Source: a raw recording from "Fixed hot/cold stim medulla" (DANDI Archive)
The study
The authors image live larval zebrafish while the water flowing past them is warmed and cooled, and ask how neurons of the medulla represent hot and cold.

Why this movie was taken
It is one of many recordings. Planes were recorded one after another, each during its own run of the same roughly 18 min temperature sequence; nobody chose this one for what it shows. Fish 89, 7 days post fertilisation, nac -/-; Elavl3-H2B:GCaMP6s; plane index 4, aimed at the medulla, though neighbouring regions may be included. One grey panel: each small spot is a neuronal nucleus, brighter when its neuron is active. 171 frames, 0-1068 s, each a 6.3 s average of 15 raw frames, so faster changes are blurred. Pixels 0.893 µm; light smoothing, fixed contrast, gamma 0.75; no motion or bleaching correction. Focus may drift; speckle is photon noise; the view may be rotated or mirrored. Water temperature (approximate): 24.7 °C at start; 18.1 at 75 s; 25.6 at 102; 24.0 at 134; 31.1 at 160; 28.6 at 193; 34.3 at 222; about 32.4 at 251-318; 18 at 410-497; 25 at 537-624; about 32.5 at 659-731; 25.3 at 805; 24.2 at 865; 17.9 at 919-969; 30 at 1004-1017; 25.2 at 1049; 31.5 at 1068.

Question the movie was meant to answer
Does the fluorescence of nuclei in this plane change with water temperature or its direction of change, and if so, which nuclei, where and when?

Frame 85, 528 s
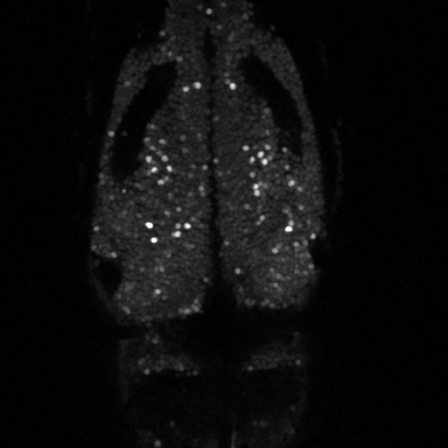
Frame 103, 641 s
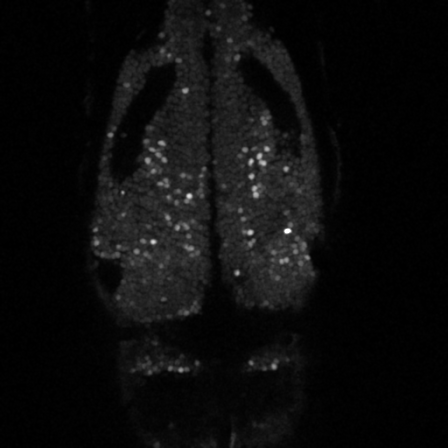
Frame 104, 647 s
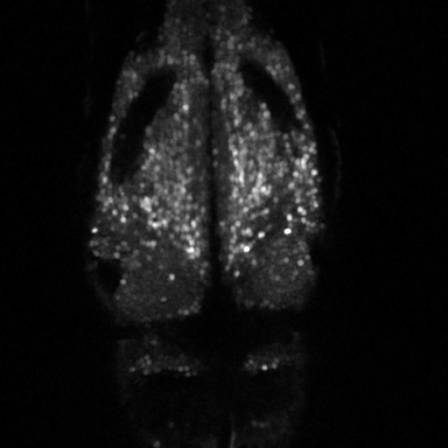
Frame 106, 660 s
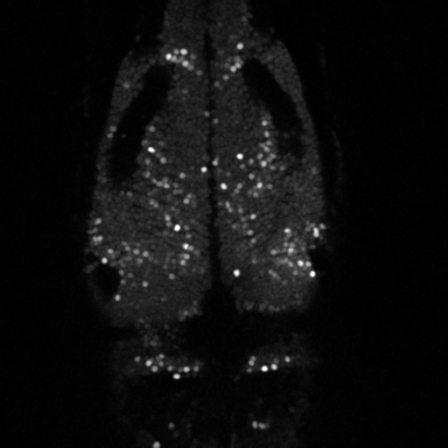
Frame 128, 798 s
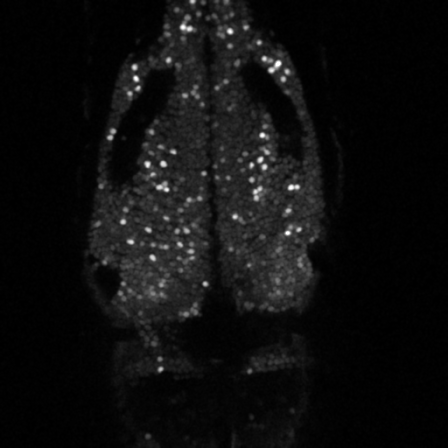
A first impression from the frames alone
Bursts follow warming that ends a long steady hold, at similar delays but different temperatures. Seen: a weak flash at 515 s and two medulla-wide bursts at 647 and 993 s. From the listed schedule, each comes roughly 18-24 s after a long constant hold ends in warming (18 °C to 497 s, 25 °C to 624 s, 18 °C to 969 s), while the water passes about 20, 30 and 26 °C. The warmings around 75-102, 134-160, 193-222 and 1049-1068 s do not follow a long hold, and no burst is visible in them in the frames available. The coolings that end the hot holds (after 318 and 731 s) show none either. Inference: the trigger may be warming after adaptation to a steady temperature, not heat or warming rate alone. The 515 s flash is much weaker, the sheets do not show every frame, and another plane of this fish reportedly burst during nearly constant temperature.

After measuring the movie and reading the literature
Hindbrain bursts repeat at one warming, not holds
In one young zebrafish the hindbrain lit up almost everywhere, usually with a jerk of the head, during the same late warming in four of four recordings, but warmings after the two other steady holds set off a burst only once in eight tries, so a steady hold alone is not the trigger.

The decisive test, one ramp given with and without a preceding hold while the tail and flow are recorded, cannot be run on this dataset. What can be counted speaks against the hold reading.

Two large bursts are real. In this plane of fish 89 more than half the tissue brightens within one 6.3 s frame at 647 and 993 s, and each event is found with a template made only from the other (r 0.78-0.79). The next frames are sharp with nuclei still bright, so blur alone is not the cause. The onset frames are smeared head to tail, which suggests that the animal moved. The 515 s flash is a small bump in other, scattered nuclei and does not belong to the series.

The other runs decide the interpretation. In 4 of 4 runs of this fish the 969-1004 s warming carries a burst; all other warmings together give 1 of 24. The burst at 647 s did not recur (0 of 3), and no run burst during the 497 s warming, although both follow longer holds. Leaving out the 969 s ramp, held warmings give 1 of 8 and unheld 0 of 16. Four of nine bursts fall outside any warming, one of them in a cooling. A steady hold is neither necessary nor sufficient.

That ramp is also the steepest complete one, 0.34-0.41 °C/s against at most 0.31 elsewhere, so steepness or size is the leading candidate. It is not proven. The 647 s burst rode a slow ramp, the steepest listed piece (z0, 0.44 °C/s) gave none before the movie ended, and fish 85 showed no clear burst on an equally steep ramp. A joint need for cold adaptation and speed, or a flow transient, stays open.

The natural explanation is a struggle or vigorous swim with broad hindbrain recruitment, as described for embedded larvae in PMC10545542, the nearest paper opened. Strong smear accompanies 8 of 9 bursts. But one burst lacks it and seven smeared frames have no burst, so movement is inferred and is not sufficient for a burst.

Could processing have produced this? Averaging 15 frames hides order and can merge several movements, but cannot create a rise that persists in sharp frames. A focus shift at the movement is not fully excluded, and gamma and fixed contrast do not create the single-frame jumps.

What remains is one fish, one repeatable time in the protocol, and 0 of 2 other fish. It is an ordinary kind of event with an untested trigger; no source paper was found.

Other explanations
1. Warming after any steady hold is sufficient (first reader). For: both bursts in this plane follow holds; all held warmings 5 of 12 against 0 of 16, p = 0.008. Against: 0 of 4 at the 497 s hold end and 1 of 4 at 624 s; five of nine bursts lie outside the 969 ramp, four of them outside any warming: steady water (13, 816 s), just after a ramp ended (547 s), and 14 s into a cooling (754 s). 5%.

2. A cold hold and a steep ramp are jointly needed. Not excluded: the only complete steep ramp follows a cold hold, and the unheld 18 to 25 °C ramp is slower (0.28 °C/s, 0 of 4). 20%.

3. Flow or pump transient at that point of the protocol. Would be time-locked too; no flow record. Fish 76 and fish 85 show no clear burst. 10%.

4. Position late in the run, or crossing about 25 °C. Against the latter: 75-102 and 497-537 s end at the same temperature with no burst during the ramp, 0 of 8. 5%.

(Rivals 1-4, the favoured 55% and 5% other or chance concern the 993 s trigger.)

5. Spontaneous struggle for the 647 s event: unrepeated in 3 of 3 other runs. 80% for that event.

6. Motion or focus artefact with no neural rise. Against: sharp bright nuclei after the onset frame. A focus change was tested by comparing the plane before and after, and is inconclusive: local-structure correlation fell to 0.54-0.55 around the 993 s bursts against controls of 0.77-0.86, and temperature-driven activity changes can also cause that. 5%.

7. Seizure or spreading depolarisation. Against: they last 1-3 frames and spare groups of nuclei; fish 76's whole-tissue floods at 327 and 697 s look different and last minutes. 2%.

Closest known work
Nearest opened: PMC10545542 (passages). Embedded larvae make escape- or struggle-like tail bends, medullary reticulospinal neurons are recruited with locomotion, and muscle contraction warps the brain image. Same: movement-linked hindbrain recruitment. Differs: no temperature stimulus in the passages read; tail recorded. Left as new: only the 4-of-4 timing to one warming, in one fish.

PMC6134141 (passages): hindbrain activity with tail tracking in restrained larvae; struggles seen but excluded; visual stimulus.

PMC8996001 (passages): gradual cooling gives a widespread hindbrain calcium surge, and it cites spreading depolarisation under noxious heat. Relevant to fish 76's floods, not these bursts.

PMC5025543 (passages): heat and cold as stressors; no imaging.

From memory only, not found: rate-dependent heat-evoked swimming in larval zebrafish (Haesemeyer and colleagues). A lead, not a test.

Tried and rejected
Frame-wide high-pass brightness also picks up cooling responses at 75, 414 and 929 s, so spatial templates were used. Those were built from the bursts; the leave-one-out version confirms them. In z16 the 929 s cooling peak passes on amplitude (z 12-13, above one burst's first frame) but not on pattern (r 0.35-0.40), and was not counted. Weaker pattern-like frames not counted: z8 188 s (z 6-10, r up to 0.44) and z0 703 s (z 5, r up to 0.45). Fish 76's 703 s peak is a whole-tissue flood. Fish 85 has no confident burst class: its 1005 s map also matches steady-water events at 609 and 722 s (r 0.48, 0.58) and 647 s in a warming (r 0.51). The before-after plane test is inconclusive, and one z0 control compared a frame with itself.

